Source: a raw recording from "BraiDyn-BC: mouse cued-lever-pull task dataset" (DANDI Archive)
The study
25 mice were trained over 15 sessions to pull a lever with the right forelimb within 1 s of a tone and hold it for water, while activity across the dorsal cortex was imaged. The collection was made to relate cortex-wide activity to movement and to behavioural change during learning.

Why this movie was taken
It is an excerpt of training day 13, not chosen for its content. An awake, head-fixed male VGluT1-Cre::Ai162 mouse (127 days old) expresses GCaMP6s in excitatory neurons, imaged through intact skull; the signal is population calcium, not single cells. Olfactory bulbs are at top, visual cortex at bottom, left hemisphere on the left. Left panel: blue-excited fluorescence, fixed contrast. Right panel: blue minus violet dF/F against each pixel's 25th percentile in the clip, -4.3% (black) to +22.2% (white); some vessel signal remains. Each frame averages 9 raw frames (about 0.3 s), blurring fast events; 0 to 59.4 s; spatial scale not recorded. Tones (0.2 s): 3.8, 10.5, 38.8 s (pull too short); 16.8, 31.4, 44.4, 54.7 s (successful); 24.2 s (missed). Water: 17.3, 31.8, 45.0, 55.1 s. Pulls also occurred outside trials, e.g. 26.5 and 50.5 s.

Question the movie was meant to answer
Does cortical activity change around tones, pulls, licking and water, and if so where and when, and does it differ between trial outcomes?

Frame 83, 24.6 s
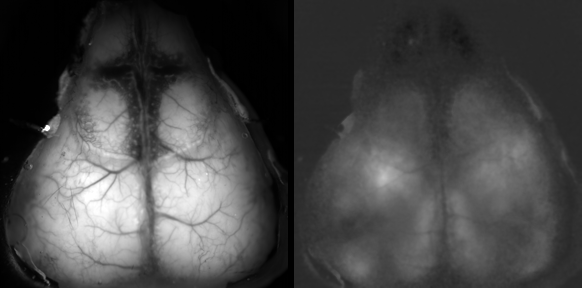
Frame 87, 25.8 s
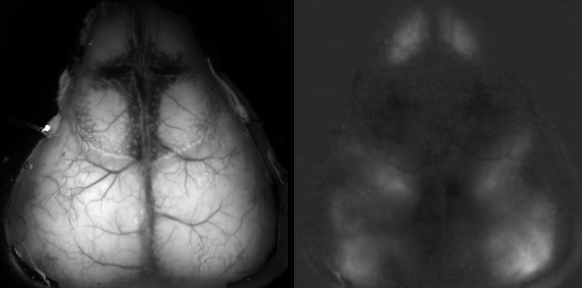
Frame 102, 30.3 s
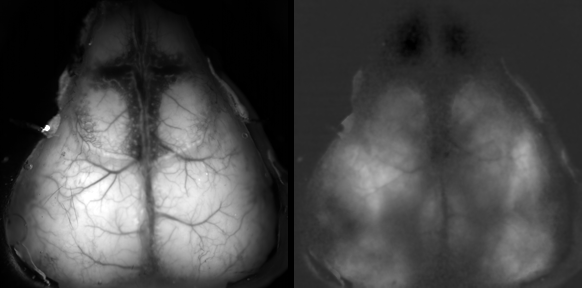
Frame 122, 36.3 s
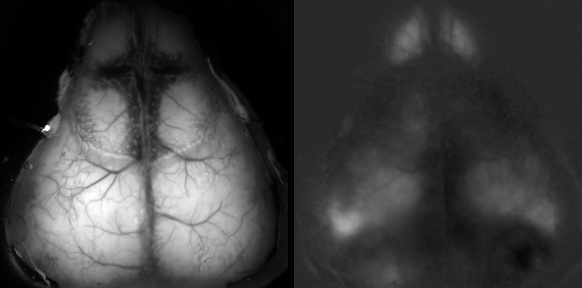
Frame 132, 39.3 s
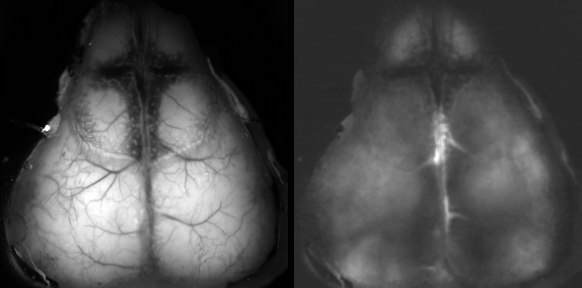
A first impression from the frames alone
One compact left somatosensory spot is both an isolated active focus and an isolated dark hole. Frames: the small left focus that outlasts its surroundings at 25.8 and 27.0 s lies, by eye in the close-ups, at about the same place as the round dark patch at 42.3 and 44.1 s and the small residual dark spot at 54.9 s. The notes treated them as separate structures. A mirror spot on the right is compactly bright at 9.9 and 47.4 s, and weakly dark at 44.1 s. Inference: a single body-part representation, perhaps hindlimb or trunk, may be driven or suppressed independently of its neighbours and often on one side, for example as one hindlimb is loaded or lifted. Recurrent local inhibition or a local vascular territory could also produce the dips.

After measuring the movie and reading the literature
One limb-map spot appears both bright and dark
In one awake mouse, a small patch of sensory cortex, probably the map of a hindlimb, sat for seconds above its surroundings and about 15 seconds later below them, so the same patch appeared first as a bright spot and then as a dark hole, at times on one side of the brain only.

The cortex of a mouse contains a map of its body. The first reader suspected that a small bright spot and a small dark hole, about 15 s apart, were one place in that map. In this mouse they are. The bright focus at 25.8-27.3 s and the compact holes at 42.6-43.8, 53.1, 54.3 and 54.9 s peak within about 5 px of each other. Compact extrema of both signs occur in 28 bright and 12 dark frames, matched by 0.5% of random sites, although the site was chosen afterwards.

Several measurements limit this. The brightest earlier focus, at 24.3-25.2 s, lies about 15 px away. Broad, partly clipped dips match less well, and pixel patterns anticorrelate only modestly. Another cortical site has stronger two-way contrast.

Could the processing have made it? The blue panel alone shows the hole while inferred violet moves oppositely, so subtraction did not create it, though it supplies about 40% of the contrast. The baseline is the 25th percentile of a 60 s excerpt, so "below baseline" is relative. It cannot make one place change sign. Averaging nine frames can only hide fast events. Motion is negligible.

The hole is not simple silence. Most of the spot's signal is shared with its surroundings (r=0.97). In the dark window it still follows them at gain 1.0, 2.2 points lower; in the bright window at 0.9, 3.2 points higher. These short windows were picked after the fact. A slow local level added to shared activity fits; inhibition is neither shown nor excluded.

It is only partly one-sided. The mirror joins at 25.5-26.1 and 43.8-44.4 s, and drops out at 26.7-28.8, 42.3-43.5 and 54.6-54.9 s.

Three of five other movies show a two-way spot: the same mouse at rest after training, at the vessel-registered place and again one-sided, and two other mice, both sides together. It is weak in the same mouse before training and unclear in one other mouse. One-sidedness therefore rests on one mouse.

Position suggests hindlimb cortex, by my estimate of brain proportions against the coordinates in PMC10097678. Limb contact or posture is a natural cause but untested: the local level ignores the whole-body load sensor, and I found no hindpaw tracking in the source.

The source passages read do not report it. The nearest opened paper, PMC10319800, finds posture and movement coding in hindlimb and trunk S1 of rats. What remains new is modest: one zone, in one mouse, with a slow two-way offset visible by wide-field imaging.

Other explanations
1. Active local inhibition of the zone: about 20%. For: it stays below neighbours while they rise at 42.6-43.2 s. Against: it rises with its ring at gain about 1. Excitatory population calcium cannot separate inhibition from lost drive.
2. Higher-gain zone following shared activity, without a signal of its own: about 8%. For: overall gain 1.24, r=0.97. Against: residual keeps one sign for seconds; f143-f144 are dark in a bright surround.
3. Local vascular territory or violet over-subtraction as sole cause: about 7%. For: roughly 40% of the contrast comes from subtraction and a vessel branch passes nearby. Against: blue falls while inferred violet rises; round rather than vessel-shaped; blue and corrected residuals correlate 0.90. Violet was inferred from an 8-bit panel.
4. Motion, baseline or display artefact: about 2% (two signs in one clip; f143-f144 unclipped).
5. Something else: about 3%.
Trunk, tail, hip or a border zone is an alternative label (about 25%), compatible with the main explanation.

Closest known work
Nearest opened: PMC10319800 (by keyword). Rat single units in hindlimb and trunk S1 encode posture and movement; hindlimbs suggested as an untracked driver. Same: body state in S1HL/S1Tr. Differs: single cells, freely moving, no focal map events. Left as new: one zone seen by wide-field imaging with a slow two-way, sometimes one-sided offset.
PMC7179949 LocaNMF (by keyword): wide-field calcium; an SVD example spans left lower-limb and right upper-limb S1; S1 components help decode paw position. Differs: no two-way slow spot or hole in passages read.
PMC10097678 (by keyword): forelimb proprioception; occasional tonic responses in held position; hindlimb S1 coordinates. Differs: forelimb, imposed movement.
PMC5328594 (by keyword): spontaneous wide-field maps including hindlimb S1. Differs: spike-triggered averages.
PMC5883328 (by keyword): running depolarizes limb sensorimotor cortex, hyperpolarizes barrel cortex. Differs: whole-area arousal effect.
Not opened: PMC3400596, PMC6814845, PMC8084136.

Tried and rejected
- Atlas registration: impossible without landmarks or scale.
- Phase correlation returned exactly zero everywhere, not trusted; a first replacement failed numerically; a gradient method with positive control worked.
- Load sensor: no relation of the local residual in the main mouse; positive in rec_16130948 (0.53, 0.44), weakly negative in rec_16130958 (-0.10, -0.28).
- "The spot stops responding": rejected within the chosen windows.
- Other-mouse sites were picked from the contrast map, so their percentiles are partly selected.
- Not run: whole sessions, raw violet movie, body video, a null for the gain/offset windows.
- Ten searches found no report of slow focal dips in hindlimb cortex by wide-field imaging; open-access titles and abstracts only.

